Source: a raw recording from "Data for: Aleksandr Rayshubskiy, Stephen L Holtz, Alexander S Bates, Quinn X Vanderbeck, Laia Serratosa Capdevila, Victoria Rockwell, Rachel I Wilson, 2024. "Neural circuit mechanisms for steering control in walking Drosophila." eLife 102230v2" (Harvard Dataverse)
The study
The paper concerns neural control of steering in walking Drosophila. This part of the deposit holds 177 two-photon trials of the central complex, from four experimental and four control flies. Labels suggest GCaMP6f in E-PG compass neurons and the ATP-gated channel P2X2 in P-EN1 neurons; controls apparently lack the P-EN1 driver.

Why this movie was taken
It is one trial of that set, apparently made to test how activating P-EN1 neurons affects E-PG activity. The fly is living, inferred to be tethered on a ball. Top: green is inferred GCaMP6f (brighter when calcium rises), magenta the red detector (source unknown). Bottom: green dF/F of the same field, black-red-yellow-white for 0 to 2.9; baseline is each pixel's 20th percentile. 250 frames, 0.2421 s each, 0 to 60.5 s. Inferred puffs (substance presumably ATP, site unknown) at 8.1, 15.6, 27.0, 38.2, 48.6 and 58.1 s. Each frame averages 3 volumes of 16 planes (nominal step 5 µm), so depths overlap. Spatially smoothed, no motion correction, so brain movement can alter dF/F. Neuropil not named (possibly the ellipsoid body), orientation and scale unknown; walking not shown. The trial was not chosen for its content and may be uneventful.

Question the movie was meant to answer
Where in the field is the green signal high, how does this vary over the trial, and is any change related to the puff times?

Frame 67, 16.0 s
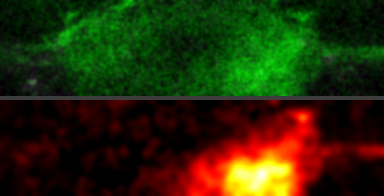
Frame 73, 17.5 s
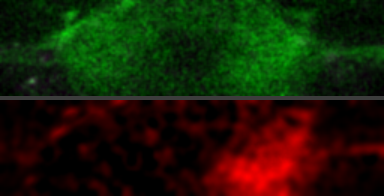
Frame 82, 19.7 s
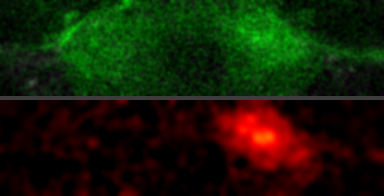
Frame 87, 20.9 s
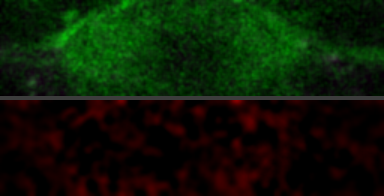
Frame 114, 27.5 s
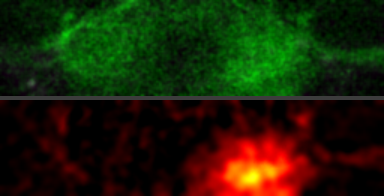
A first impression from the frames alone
Puffs two to six each recruit the same lower-flank E-PG group, whatever the compass was doing beforehand. Seen: after the puffs at 15.6, 27.0, 38.2, 48.6 and 58.1 s, GCaMP6f dF/F in the lower flank first rises within about 0.5 s, peaks at about 0.7-1.0 s and mostly fades within about another second. Raw signal brightens too and there is no brain shift. The preceding state differed each time: a collapsing bump, near silence, a weak upper bump, weak lower activity, and near silence after a lower-middle bump. Known: P-EN1 neurons project to the ellipsoid body with an offset, so uniform drive might be expected to move an existing bump relative to its position. Inference: the recurring absolute site suggests that ATP reaches one P-EN1 subset, acting as a local write signal.

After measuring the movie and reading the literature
Puffs send fly compass activity to one spot
Five of six puffs onto a living fly's brain lit up the same patch of compass neurons within about a third of a second, even though activity beforehand looked different, and the paper behind the movie already says this is what tended to happen.

What cannot be tested comes first. The files offer no walking, no moved pipette, no second trial of fly 22, and one control movie with puffs. So the place of response can be measured, but which P-EN1 neurons were hit cannot.

E-PG neurons form the fly's compass: one bump of activity on a ring marks heading. P-EN1 neurons link the protocerebral bridge to that ring with a fixed shift. Does exciting them nudge the bump, or send it to a set place?

In fly 22, five of six puffs sent activity to the same lower right patch. It rose within 0.3 s, peaked at 0.55-0.78 s and halved 0.5-0.7 s later. The five maps correlate at 0.97, those just before at 0.18. Each rise (1.06-1.97) exceeded every puff-free window (maximum 0.29). Raw brightness more than doubled there, the opposite flank stayed flat, and the brain moved at most one pixel. The first puff came with brain movement and gave no such rise.

'Whatever the compass was doing' must be narrowed. Landing position barely depended on start (slopes 0.07 and 0.04), but starts were mostly weak, and in four of five the brightest point was already in the same flank. Fly 17 adds six of six puffs, one from a strong bump elsewhere, though its response meets the field edge.

Across driver flies, 17 of 20 puffs evoked a rise beyond any puff-free window, against 0 of 7 in the control. Sameness of site is weaker: it beats ordinary active frames in two of four driver flies (22 and 17), not in 19 or 23. The site also lights up without puffs (43 and 46 s). Depth averaging, smoothing and cropping could merge neighbouring groups into one apparent patch, but not create the timing.

The best explanation is that ATP reaches one local set of P-EN1 neurons whose wiring excites one set of E-PG neurons (about 85%). The source supports it: the tip sat in the bridge, near glomerulus 4, with a dye bolus there. 'Write signal' is untested; the response fades within seconds. Self-turning is not excluded, but the paper's turns come 1.0-1.5 s after the jump, too late for this onset.

None of this is new. The source's Methods say 'the bump tended to jump to the same location in every trial', and that puffs were timed by hand to exploit it, so starts are not random. These measurements put numbers on that sentence. What is left, a bump raised from near silence, rests on two puffs in a cropped field.

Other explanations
1. Fixed-offset shift of the existing bump, about 6%. Against: slopes near 0 in flies 22 and 17; a strong upper bump in fly 17 (2.36 before the 2.0 s puff) moved to the usual site. For: starts were weak or in the same flank in most fly 22 puffs, and experimenters timed puffs by hand to maximise jumps, so starts are not random.
2. Movement or pressure artefact, about 1% for puffs 2-6. Against: shift at most 1 px, raw signal up, opposite flank flat. Plausible for puff 1.
3. ATP acting without P-EN1, about 3%. Against: 0 of 7 control puffs exceed puff-free windows. For: brightening at one place at 3.5 and 34.4 s in the control, and an in-sample control rise of p=0.04; activity was there before both puffs. One control fly only.
4. Puff-evoked turning brings the compass to one heading, about 4%. Walking not shown. Against: the paper times compensatory turns 1.0-1.5 s after the jump, later than this onset.
5. Spontaneous use of a favoured site, about 1% in fly 22: the site is used without puffs, but size and timing exceed puff-free windows. For fly 19's site this is not excluded as an account of where, though it is for when.

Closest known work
PMC12279373 (opened; nearest): same dataset, same statement of a recurring landing site; differs only in lacking, in the text I read, a landing-versus-start measurement, so little is left as new.
PMC9477501 (opened, passages): PEN_a bridge-to-ellipsoid-body wiring with a fixed shift, consistent with a fixed site; no puffs in the passages read.
PMC5440168 (opened, passages): optogenetic P-EN activation with E-PG imaging in dissected brains; no test of site.
PMC10881397 (opened, passages): ATP/P2X2 in the bridge, on PFL2 cells, behaviour as readout.
PMC10881393 (opened, passages): focal stimulation of FC2 columns sets goal angles; different cells.
Not readable: Green et al. 2019, which the source cites for the procedure and for bump jumps, and Green et al. 2017; the ids I tried from memory are not in the open collection.

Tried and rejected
Motion: rejected for puffs 2-6, not puff 1. Chance: rejected with leave-one-out boxes and active puff-free frames in flies 22 and 17; the same map test did not support a special site in flies 19 and 23. Fly 19 as a test of fixed site: rejected, its starts did not vary. De novo bump: not established. Projection and display: each frame averages 3 volumes and 16 planes, so it blurs onset by up to 0.24 s and can merge ring positions at different depths; smoothing and the crop pull centroids together, chiefly in y. They could make neighbouring E-PG groups look like one site, but could not create puff-locked timing or a raw rise in one flank only. In flies 17, 19 and 23 the response peaks at or near the lower edge, and fly 17 nears the top of its display scale, so sameness of site there is less secure than in fly 22, where the peak lies inside the field. dF/F was read by summing colour channels (approximate); raw green agrees. A check returned no output, cause unknown; rerun as checks.

